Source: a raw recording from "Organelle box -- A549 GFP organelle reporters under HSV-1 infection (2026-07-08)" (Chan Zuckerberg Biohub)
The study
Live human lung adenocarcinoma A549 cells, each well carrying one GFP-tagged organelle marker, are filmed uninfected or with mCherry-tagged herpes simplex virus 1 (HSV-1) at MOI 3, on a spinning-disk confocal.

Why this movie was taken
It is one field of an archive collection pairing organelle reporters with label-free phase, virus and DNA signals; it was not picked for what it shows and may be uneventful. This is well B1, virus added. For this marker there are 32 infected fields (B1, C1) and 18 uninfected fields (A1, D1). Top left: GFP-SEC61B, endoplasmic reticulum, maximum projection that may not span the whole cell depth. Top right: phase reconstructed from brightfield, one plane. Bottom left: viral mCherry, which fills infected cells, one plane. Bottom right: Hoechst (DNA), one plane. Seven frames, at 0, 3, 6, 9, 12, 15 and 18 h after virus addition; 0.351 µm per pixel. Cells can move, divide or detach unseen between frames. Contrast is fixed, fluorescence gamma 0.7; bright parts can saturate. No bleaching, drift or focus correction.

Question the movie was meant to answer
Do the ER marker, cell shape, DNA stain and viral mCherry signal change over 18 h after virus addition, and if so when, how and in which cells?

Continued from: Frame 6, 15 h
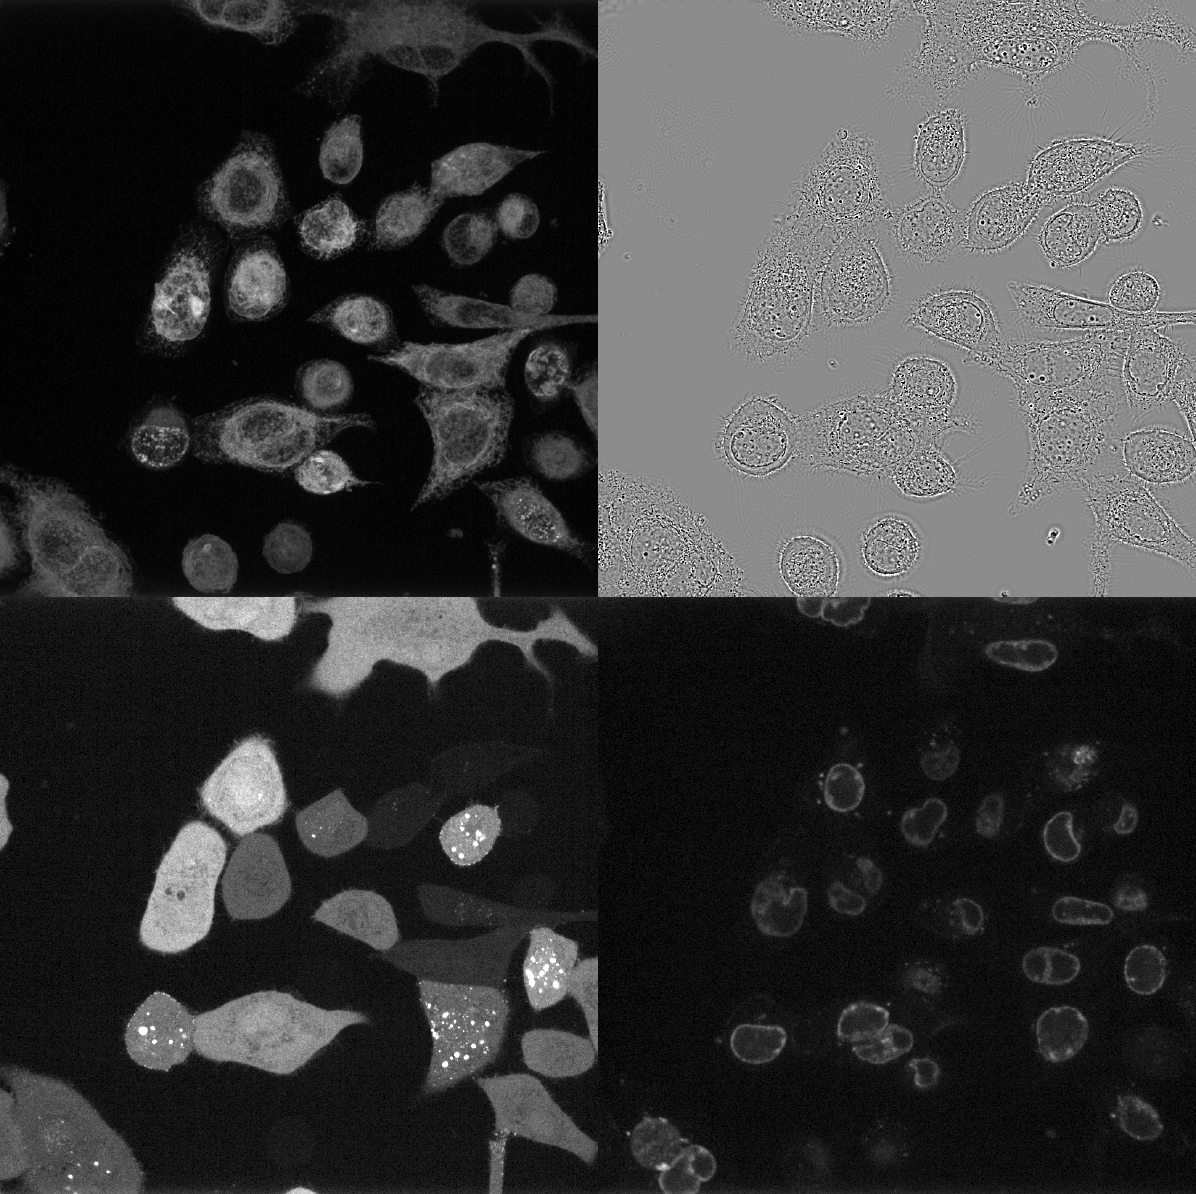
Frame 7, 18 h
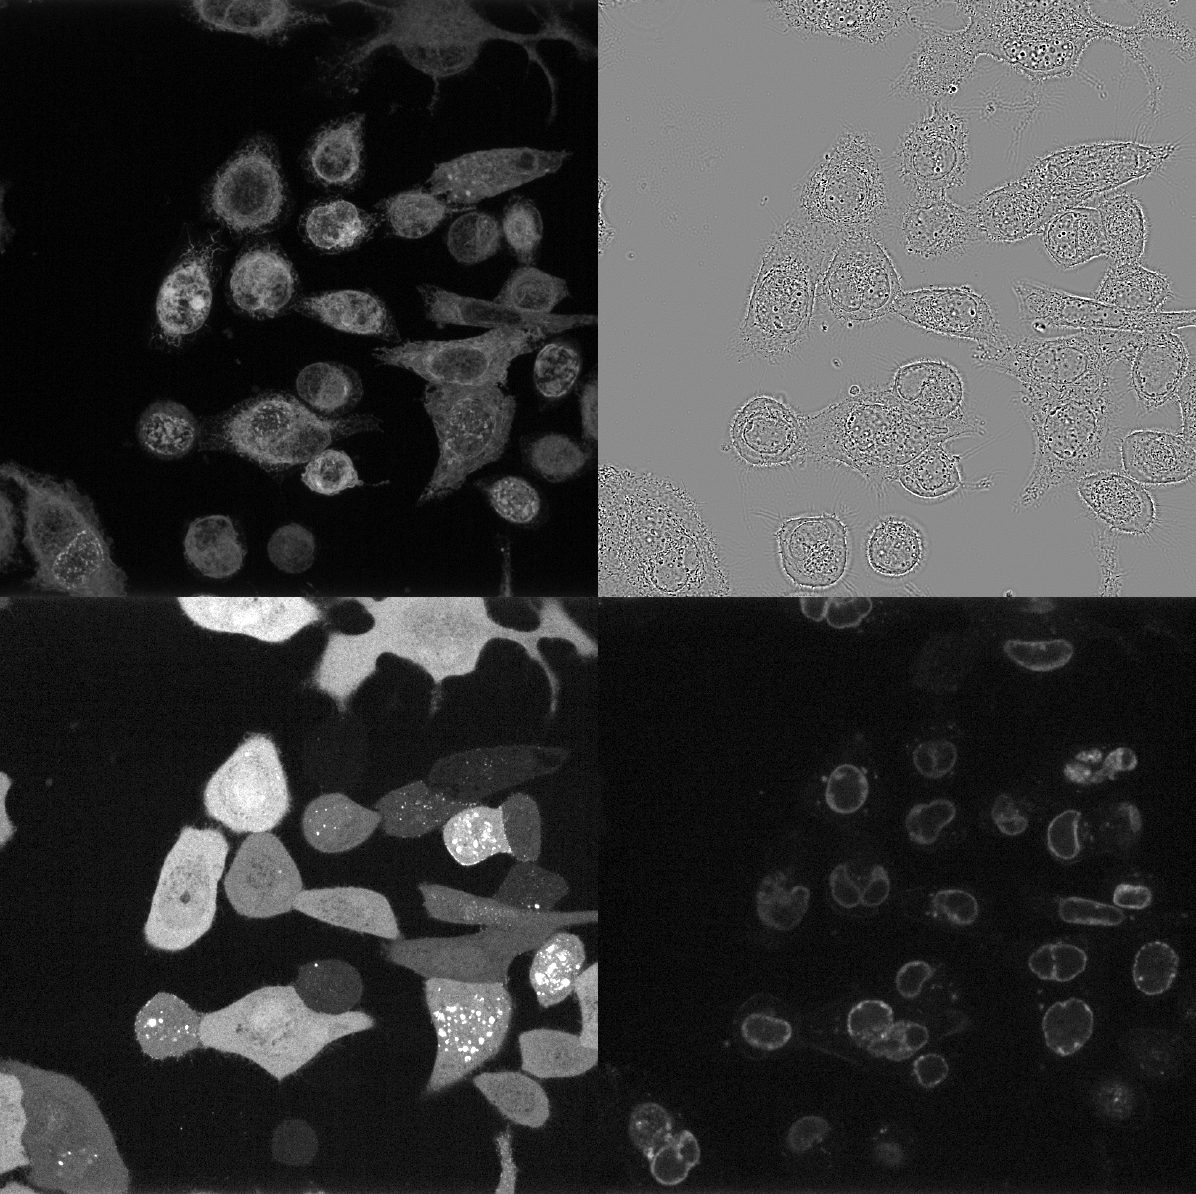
Viral reporter now reaches nearly every cell, and ER reorganisation extends to cells that kept a lacy network at 15 h. Faint mCherry appears in several late cells, including the round one above the lower binucleate cell, while the earliest positive cells change little. Two exceptions carry displaced chromatin: a rounded cell at the bottom has a hollow, crescent-like nucleus, though it was blurred before, and the compact ER-rich cell beside the binucleate one has held a hollow nucleus since 9 h with mCherry barely above background. Both are probably infected with little reporter, although cell damage is not excluded.

SEC61B turns granular over one nucleus of the lower binucleate cell and one in the large lower-left cell. In each pair it chooses the nucleus with the emptier interior, tying the change to how far that nucleus has progressed, probably through reorganised nuclear envelope or perinuclear ER. The puncta-rich right-hand cell gains granules over its hollow nucleus too, but they do not coincide with its mCherry puncta, which argues against bleed-through.

A lower-right infected cell retracts into an oval, while other cells re-spread. Most remain attached without obvious lysis. The elongated upper-right cell has clumped, lobed chromatin; it occupies the place of the two small round cells seen at 9 h, so failed division or fusion may have left it multinucleate.

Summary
HSV-1 uses the host nucleus to copy its genome and the ER to make its glycoproteins, so mCherry, Hoechst and SEC61B follow different parts of the same takeover. The first change is in cell shape: ER-covered area shrinks from 52% of the field at 0 h to 38% at 6 h and 30% at 18 h, largely before most cells show reporter. mCherry appeared in a few cells at 6 h, rose at 9 h, spread through the central group by 12 h and reached nearly every cell by 18 h. Different entry times, viral doses and secondary spread could all explain this staggering.

From 6 h in the first positive cells, and plainly from 9 h, chromatin formed rings or crescents around Hoechst-poor interiors, probably pushed outward by replication compartments (PMC6832731). SEC61B began concentrating around nuclei at 6-9 h, then formed clumps or granules, mainly over hollow nuclei, at 15-18 h. Some rounded cells later re-spread, and most remained attached without obvious lysis. Late infection here looks like extensive internal remodelling more than rapid cell destruction.

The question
Largely answered. mCherry turns on from 6 h in a few cells to nearly all cells at 18 h. Chromatin redistribution begins at 6 h and is widespread by 15-18 h; uninfected nuclei show no comparable hollowing. ER changes are real but uneven: perinuclear concentration by 9 h, then clumps and granules in some cells, while others stay lacy; similar granules occur in another infected well and are absent from the uninfected fields examined. Cell shape does not track mCherry cell by cell, but the field-wide contraction goes with virus: ER cover fell in three infected fields across two wells and rose in three uninfected ones, where cells kept dividing. Whether viral genes or the inoculum start it is not shown. Hoechst dims from 3 h and also dims in uninfected fields, so dimming alone is not a viral effect.

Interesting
1. In the lower binucleate cell and the large lower-left cell at 18 h, SEC61B granules cover the nucleus with the emptier interior far more than its partner. Both pairs formed during the movie, from cells lying separately or overlapping before, so the nuclei may have been infected at different times and then joined by fusion. Moderate confidence in the pattern, low in fusion, as overlap is possible. Test with z-stacks, a membrane label, lamin and the viral replication protein ICP8.

2. The earliest, brightest cells remain mostly diffuse, while some later, dimmer cells fill with mCherry puncta (15-18 h). Puncta therefore do not simply follow reporter amount; lysosomal delivery may differ, since ICP34.5 can block autophagy through Beclin-1 (PMC9655901), or some cells may take up neighbours' debris. Confident in the pattern, not the cause. Test with LAMP1, LC3 and mixed-cell uptake assays.

3. Chromatin can hollow before or without visible reporter. A small round upper-right cell had pocketed chromatin at 9 h and became mCherry-positive by 12 h; a compact ER-rich cell kept a hollow nucleus from 9 to 18 h with almost no mCherry. Replication may outpace reporter, or some genomes may express it poorly. Moderate confidence. Test with ICP4 and ICP8 staining and a replication inhibitor.

